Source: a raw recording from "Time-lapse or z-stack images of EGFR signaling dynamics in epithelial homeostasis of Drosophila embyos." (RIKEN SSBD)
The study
The authors film living Drosophila embryos from about stage 10-12 onward by confocal microscopy to ask how EGFR-ERK signalling and contact with the vitelline membrane bear on epithelial integrity. The collection includes control and Egfr mutant embryos, laser wounds and cultured fragments.

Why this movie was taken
It images ERK activity and the space outside the epidermis together, in part of the body of one embryo listed as stage 11. No mutation or wound is stated. Top (grey): rhodamine-dextran, injected before imaging between epidermis and vitelline membrane, marks fluid-filled gaps; maximum projection. Bottom, same field: ERK FRET sensor, YFP/CFP ratio about 3-12 µm under the detected surface, blue (0.95, low) to red (2.07, high); brightness is YFP intensity. Stacks of 26 planes, 1 µm apart, every 5 min, 0-345 min from the first frame; 0.375 µm/pixel before any resizing. Eight frames are black (missing files) and the focus range was shifted. The sensor also responds to Cdk1 in mitotic cells. Ratios in dim regions, dextran-filled gaps and at the rim are unreliable; bleaching, depth and autofluorescence can shift colours, and drift is uncorrected.

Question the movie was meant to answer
How are ERK activity and fluid-filled gaps distributed over the epidermis, and how does each change with time?

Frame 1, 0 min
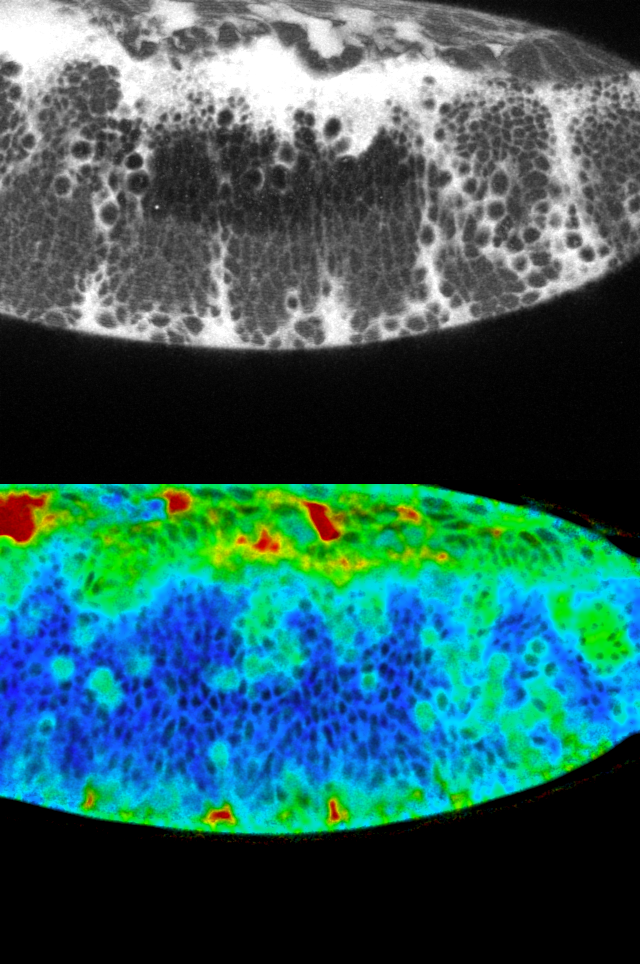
The epidermis of this stage 11 embryo is a single-layered epithelium beneath the rigid vitelline membrane. Its cells still divide, rounding up toward the outer surface, while furrows mark off segments. From other work, EGFR ligands released by restricted groups of cells activate the receptor and, through Ras, Raf and MEK, ERK in nearby cells, supporting patterning and survival. Here the sensor reports that activity while dextran shows where the epidermis has separated from the membrane, so the movie can ask whether signalling and contact change together.

At the start, the fluid layer is uneven. Fluid fills a broad depression along one flank and the furrows between segments, and outlines many rounded cells. A central lateral patch largely lacks dextran. Its cells may press against the membrane, but this part of the embryo bulges highest, so the imaged range may simply begin beneath its outer surface.

ERK activity is patterned too: it is low across most of the lateral epidermis, and higher along the flank by the depression and in a cell cluster near the tapering end. Scattered round cells with raised ratios are probably mitotic, so Cdk1 may account for them. The most extreme ratios coincide with dextran pools and furrows, and cannot be read as ERK activity. Low ERK and the dark patch overlap centrally, but that patch is not yet secure evidence of contact, still less of a causal link.

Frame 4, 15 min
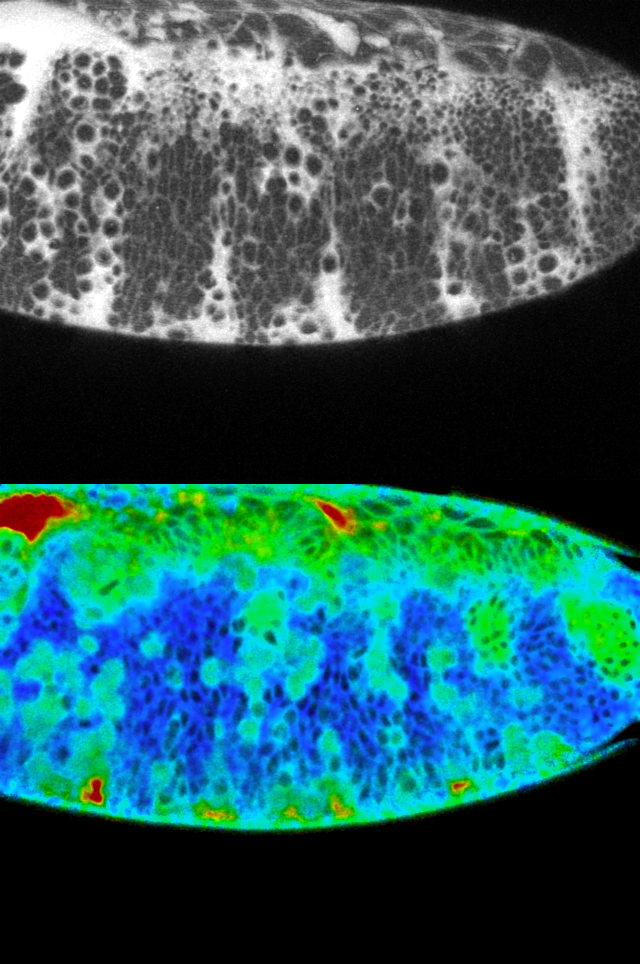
Epidermal cells divide in local waves. The large group of rounded cells near the tapering end peaks around 5 min and then falls to about half by 15 min, as other groups round up in the segments farther from that end. Patches of raised ratio appear and fade with them, as expected if Cdk1 drives the sensor.

By contrast, a cluster one segment in from the tip gains ratio although its cells look small and unrounded, and the cluster at the tip persists. These are better candidates for genuine ERK activation, possibly in tracheal placodes, where ERK is phosphorylated before they invaginate (PMC6707767).

The fluid picture changes as well. By 15 min the broad flank pool has thinned to expose small cell apices, and dextran outlines cells in the formerly dark central patch. The embryo's outline draws inward by about 1.5 µm over the same interval, so the imaged range has probably moved up toward the membrane and now includes the thin fluid film over these cells. The patch's earlier darkness is therefore weak evidence for tight contact, and its disappearance does not show that cells let go.

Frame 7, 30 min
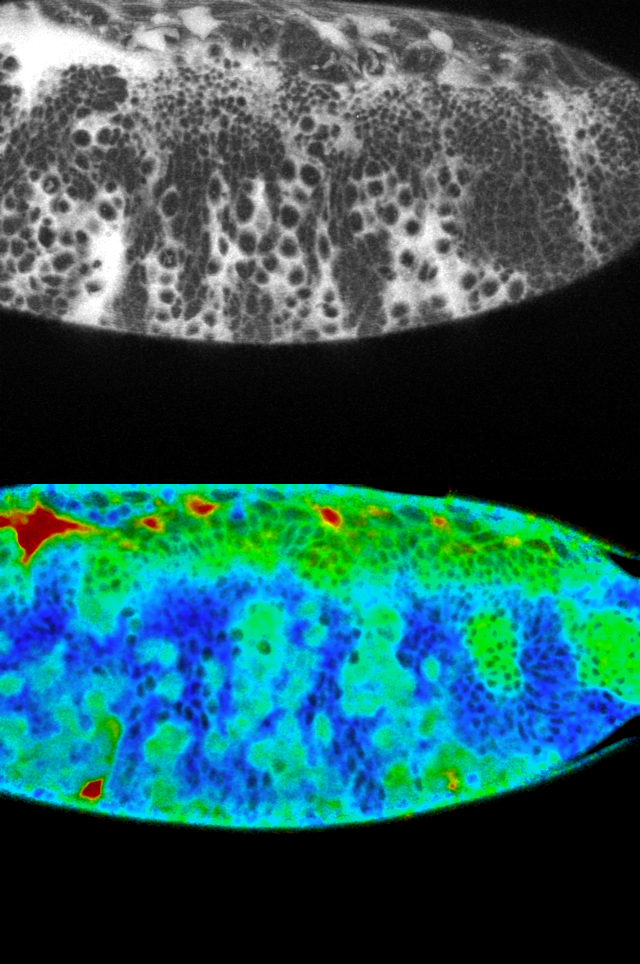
Another wave of divisions now sweeps the central lateral segments, probably reshaping contact with the vitelline membrane. Scattered rounded cells at 15 min become broad bands of them by 25-30 min, with dextran filling the spaces around them, while narrow, unrounded neighbours still largely exclude it. Domed mitotic cells probably leave gaps between their shoulders, so the gaps need not mean lasting detachment. Near the tapering end, where the earlier wave has passed, small cells again form a sheet with little dextran.

Ratios rise with many of these rounded cells, consistent with Cdk1. Conversely, a rounded group beside the flank packs into smaller profiles by 30 min, and its raised patch shrinks, as expected on mitotic exit.

The cluster one segment in from the tip stays high among small cells, longer than one mitosis should last. Weaker patches recur at its level in successive segments, supporting ERK activity in tracheal placodes, though mitotic signal overlaps some of them.

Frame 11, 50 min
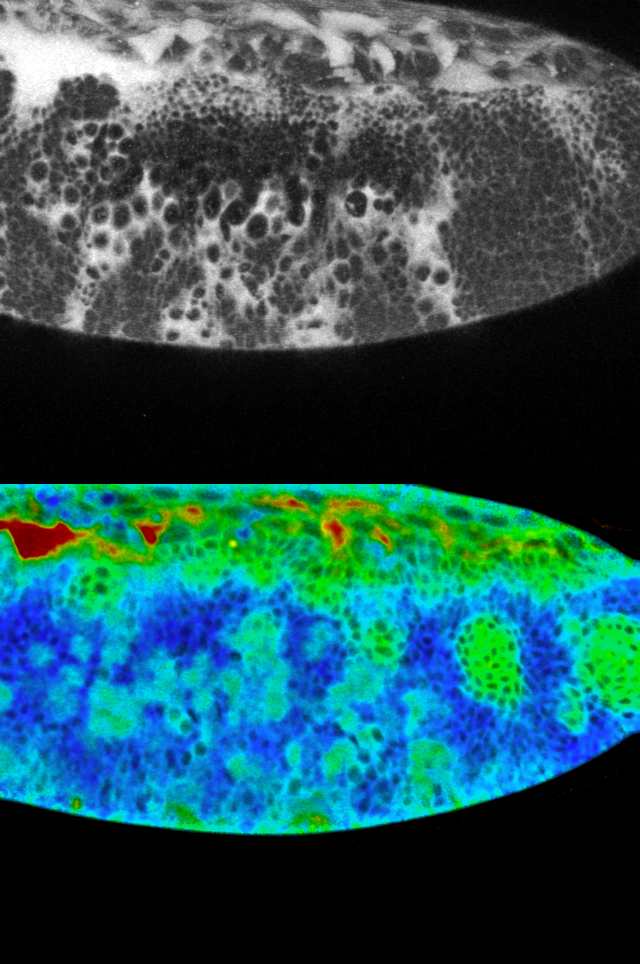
The lateral epidermis is coming out of its division wave. Between 30 and 50 min, many rounded cells give way to small, packed profiles, most clearly in the segments farthest from the tip, and the fluid furrow there shrinks. This supports the idea that mitotic gaps are transient. Division is not over, as large round cells remain along the mid-lateral band.

Just above that band, toward the flank, a patch darkens by 40 min and broadens by 50 min as dextran disappears from between its cells. The cells might be pressing against the membrane, but the embryo's outline widens by about 2 µm in the same step, so the imaged range has probably sunk and now starts beneath this highest part of the surface. The patch cannot be used to relate contact to ERK.

The cluster one segment in from the tip keeps its high ratio with a sharper edge, outlasting the local mitoses and reaching its highest value near 50 min. In the next segment, a broad raised area resolves into a compact cluster of small cells, strengthening the case for placode-associated ERK activity. A small raised group also appears ventral to the cluster at the tip by 40-50 min, perhaps another patterned site of EGFR signalling.

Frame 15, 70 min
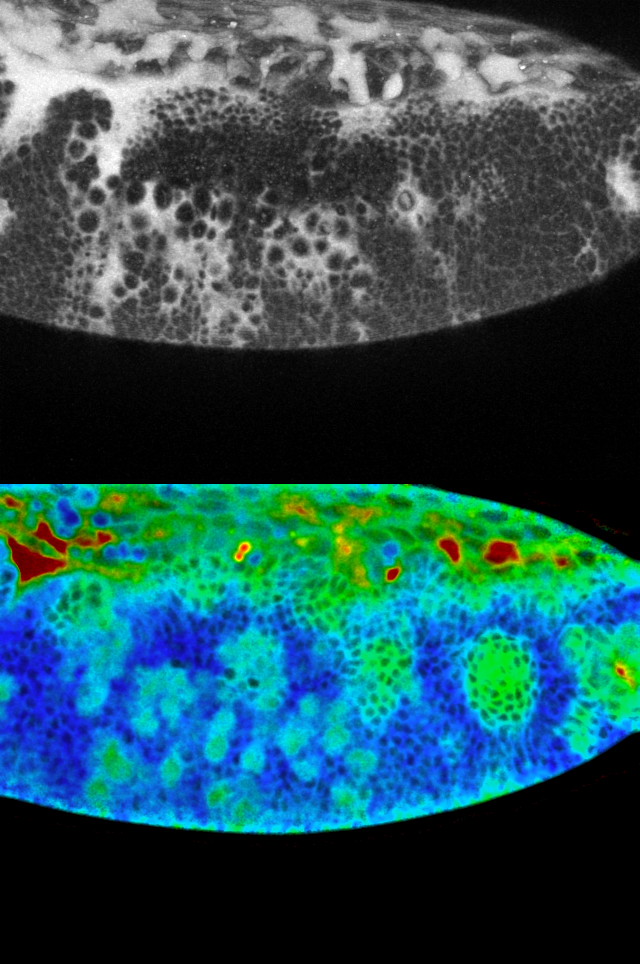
Placode-like clusters with high ERK activity now begin to lose contact with the vitelline membrane. In the cluster at the tip, a dextran pool appears by 60 min and grows, probably as cells constrict apically and sink inward; the extreme ratio inside it is unreliable. One segment in, small cells become finely outlined by dextran by 70 min while their ratio stays high, perhaps an early stage of the same process. The third cluster broadens and stays raised. From other work, EGFR-ERK signalling and mitosis together drive tracheal placode invagination (PMC6707767), but the frames show no clear tubes yet.

Elsewhere the division wave retreats from the tip. Rounded cells in the nearer lateral segments stay numerous until about 60 min, then repack, excluding fluid and losing their raised ratios, as expected when Cdk1 falls. Non-tracheal epidermis is known to flatten quickly again after mitosis (PMC6707767). Farther away, cells still round up in dextran.

The dextran-poor patch fuses into a continuous band by 55 min and holds. It covers the part of the embryo nearest the objective, where the imaged range probably starts below the surface, so it does not show whether these cells touch the membrane.

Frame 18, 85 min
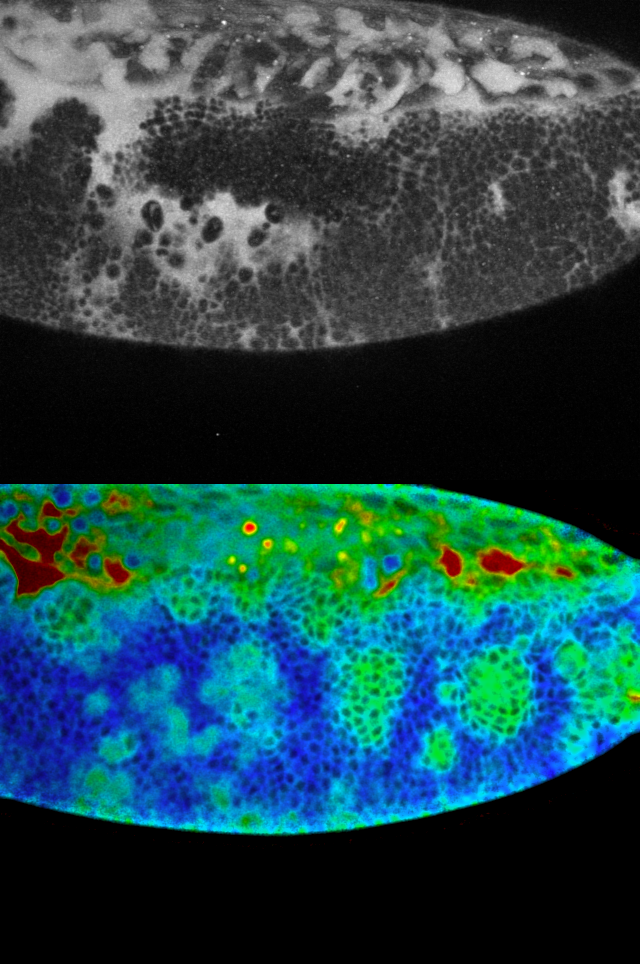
The placode-like cluster one segment in from the tip now appears to begin invaginating. Its fine dextran outlines form a small ring by 80 min and merge into a central slit by 85 min, so its apices are probably pulling inward, as at the tip. Its ratio remains high, though slightly below its 50 min peak. The next cluster keeps a raised ratio and sharpens while dextran stays out, so ERK activation probably precedes sinking; constriction itself is not resolved.

Elsewhere the division wave nears its end. Rounded cells beside the ventral-side margin appear with raised ratio around 75 min and have largely repacked by 85 min, a duration that fits mitosis. Fluid leaves most of the lateral epidermis but merges into one pool in the mid-lateral region, around a few large oval cells. Repacking neighbours may be pushing fluid there, or the floor may be sinking, so not every gap closes promptly.

A small high-ratio group appears ventral to the clusters between 70 and 75 min and strengthens by 85 min while its surroundings stay low. It lies among small cells, which makes new ERK activation likelier than a lone mitosis.

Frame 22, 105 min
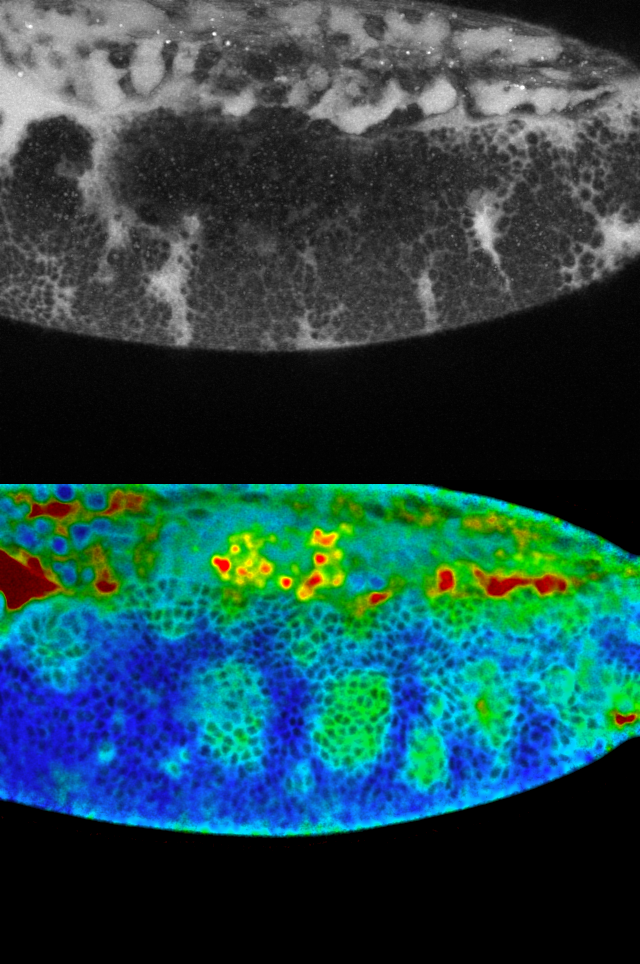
The placode-like cluster one segment in from the tip now probably invaginates in earnest. Its slit opens into a dextran-filled pit by 95 min and draws out ventrally by 105 min, while the high-ratio field shrinks and weakens around its centre. ERK may be falling, or the active cells may have sunk below the sampled depth; the central peak lies in fluid and is unreliable. The next cluster stays high without a pit, and the one beyond sharpens, so the sequence seems to proceed away from the tip.

Cells farther from the tip complete mitosis: the oval cells and their raised patches vanish by 95 min, and small packed profiles replace them. The large pool around them disappears too, which fits repacking, but blurred fluid lingers along the edges of the widening dextran-poor band. Some fluid therefore probably lies above the imaged range, so neither full drainage nor broader membrane contact is established. Fluid in view collects in narrow grooves between segments.

The small ventral group has persisted for 30 minutes beside one such groove, favouring ERK over mitosis. Near the tip, larger rounded profiles reappear in dextran, perhaps another division round.

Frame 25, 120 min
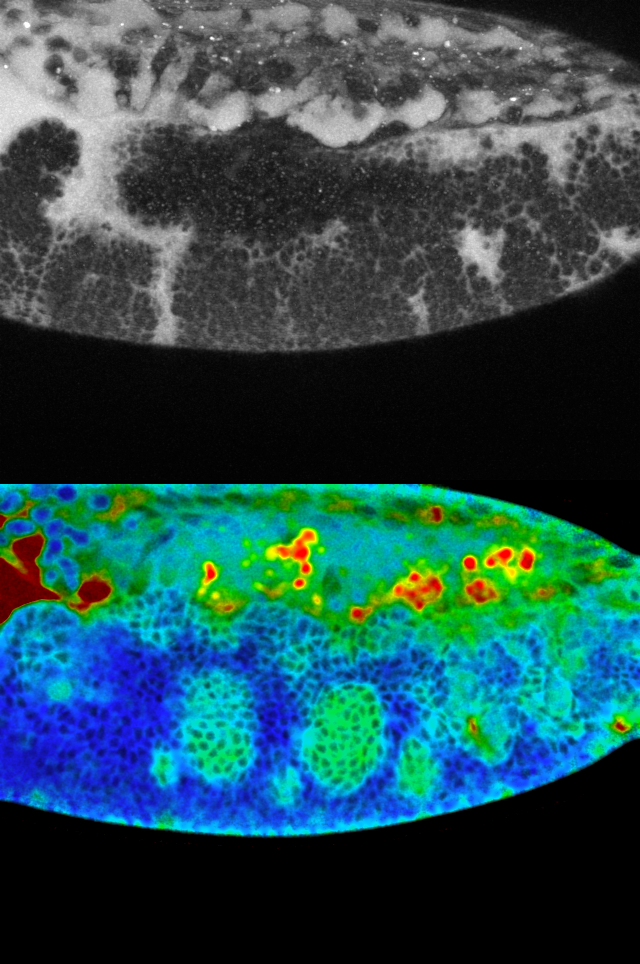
The placode-like clusters keep maturing in sequence away from the tip. In the cluster one segment in, the dextran pit broadens by 115-120 min while its high-ratio field contracts to a narrow slit, as expected if cells keep sinking inward; lower ERK in the cells left outside is also possible. The next two clusters become sharp-edged ovals. The farther one hardly gains ratio and remains below its neighbour, so its sharper outline reflects the clearing of mitotic signal around it more than new activation. Their cells stay small and largely exclude dextran, so raised ERK without a pit still looks like the earlier stage.

The small ventral group persists, and similar small groups now stand out at the corresponding positions in the next two segments. This repetition favours patterned ERK activation over chance mitoses.

Farther from the tip, a groove becomes continuous and joins a widening pool that reaches the flank depression, while dorsal fluid spreads along the epidermal edge nearer the tip. Fluid thus cuts into the far end of the dextran-poor band, over epidermis whose ERK ratio is low: low ERK does not guarantee contact.

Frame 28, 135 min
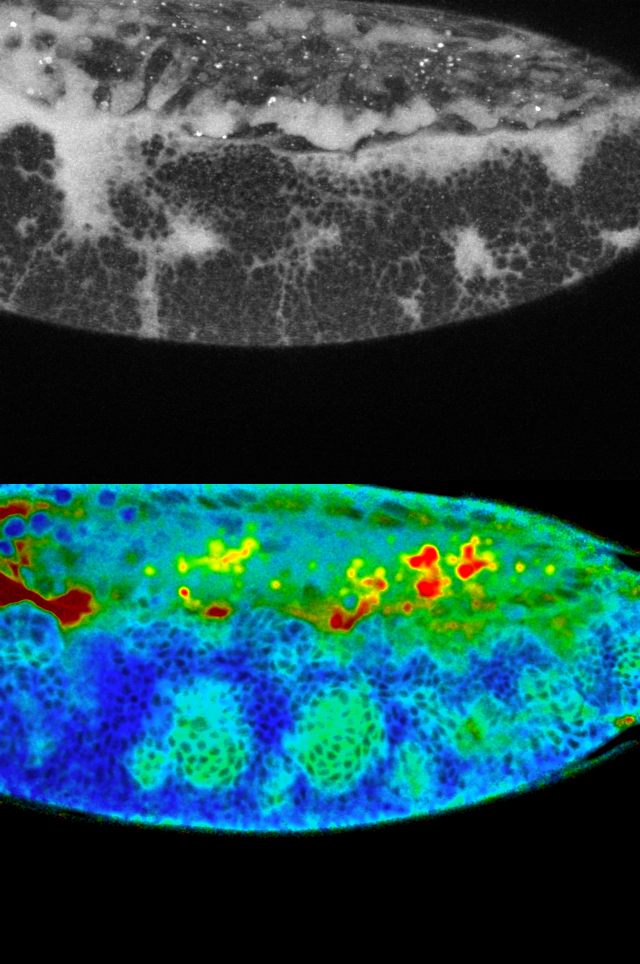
Fluid over the lateral epidermis is rerouted between the placode-like clusters. The link between the flank pool and the far groove pinches off by 130 min, leaving a compact pool that by 135 min overlies the dorsal part of the farthest placode-like oval. Cell outlines blur there in the sensor image, and more weakly in the next oval toward the tip, where dextran also gathers. Both may be starting to sink, but no clear pit is resolved.

The dextran-poor lateral band vanishes between 130 and 135 min, when dextran suddenly outlines small cells across almost all of it. At that step the embryo's outline draws inward by more than 1 µm and an outer rim reappears, so the imaged range has almost certainly moved back up to include the surface film. The band is best read as tissue whose apices had lain above the range, not as a seal that broke. The cells revealed are small and packed, so the division wave has truly ended here, and their ERK is mixed, mostly low.

The small ventral group beside the farther oval strengthens while its counterpart nearest the tip fades, suggesting ERK activation also proceeds away from the tip.

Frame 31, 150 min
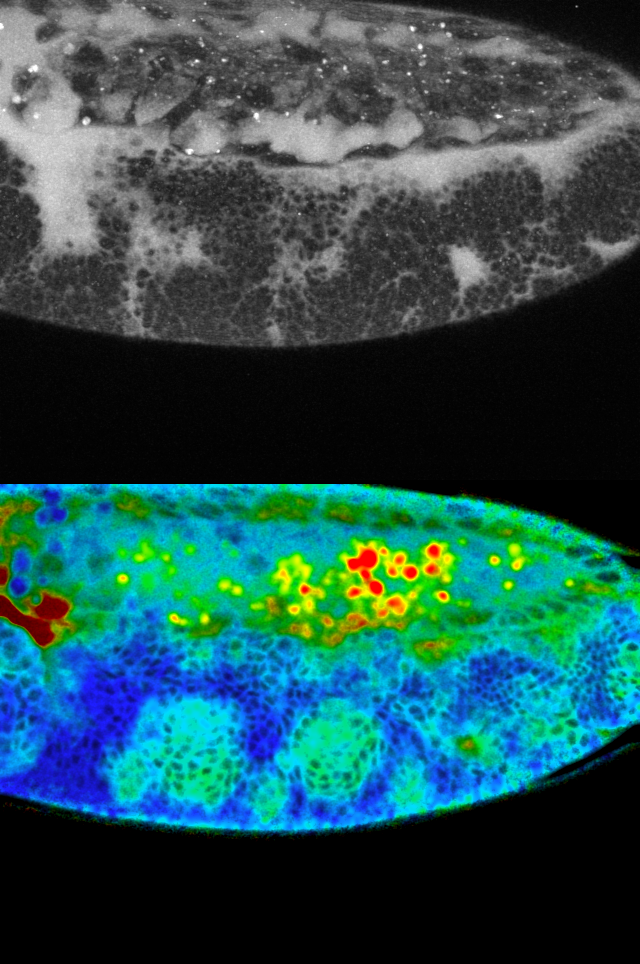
The farthest placode-like oval probably has a shallow, temporary dip over it, not an invagination. The dextran pool there stays compact until 145 min, then breaks up by 150 min as cell outlines re-emerge inside it and fluid links back toward the flank pool. Cells may be pushing back up or neighbours closing in, which weakens my suggestion at 135 min that this oval was starting to sink. Its ratio stays high, as does the next oval's, so ERK remains active without a lasting pit in either.

One segment in from the tip, by contrast, the pit persists and becomes more sharply bounded, while the surrounding raised ratio keeps fading, consistent with continued internalisation or falling ERK outside.

Between the two ovals, fluid extends the segmental groove to the ventral-side margin. The farther segments shift away from the tip while the pit barely moves, so uniform drift is unlikely; early germ-band retraction is one possibility.

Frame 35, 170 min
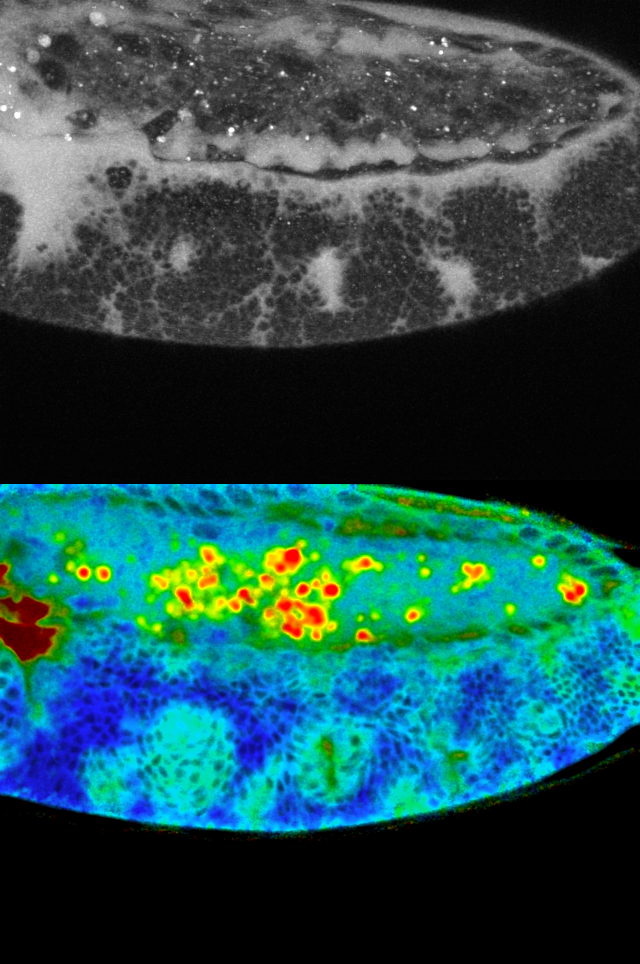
The second placode-like cluster in from the tip now probably invaginates, supporting a sequence that proceeds away from the tip. Fluid over this oval gathers into a compact pool by 155-160 min, elongates dorsoventrally by 165 min and forms a deeper-looking slit by 170 min. Its raised-ratio field rings the opening, then weakens and narrows, as in the earlier cluster. Cells may be leaving the sampled depth or ERK may be falling, while the peak inside the slit lies in fluid and is unreliable. ERK stayed raised here for well over an hour beforehand, so activation alone probably does not set when cells sink.

The farthest oval's scattered fluid condenses into a small, round spot by 170 min. This reopens the possibility of a beginning pit, which I dismissed too firmly at 150 min, though its sensor image shows no opening yet.

Dorsal to that oval, a strip of small low-ERK cells looks darker at 165 min but is again outlined by 170 min, a change small enough to come from a brief focus shift. Around it fluid increases as the flank depression widens onto the epidermal edge, so contact there is not clearly regained.

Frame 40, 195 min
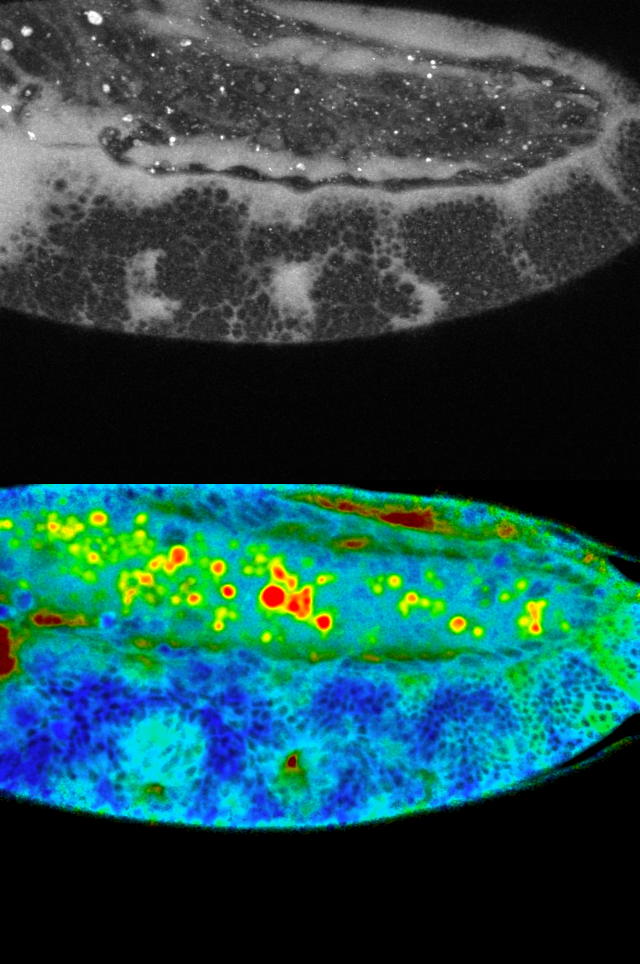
The second placode-like cluster in from the tip keeps sinking. Its dextran slit broadens until about 180 min, then becomes a compact pool, while the opening in the sensor image changes from a slit to a smaller pore by 195 min without closing. The raised-ratio field shrinks with it. In the first cluster the opening almost disappears from the sensor image and little raised ratio is left around it. Surface fluid remains over both, so internalised placodes probably leave a dimple behind.

The farthest oval now probably starts to sink, reviving my 135 min suggestion. Its fluid spot persists, a second pool forms at its ventral edge by 185 min, and the two join in a curved groove by 195 min. Its ratio stays raised but its border softens; the peak at its ventral edge lies in fluid and is unreliable.

The pits and the flank edge all shift away from the tip, so drift could contribute as well as germ-band retraction. Between the deepening dorsal segmental notches, low-ERK cells mostly keep close contact.

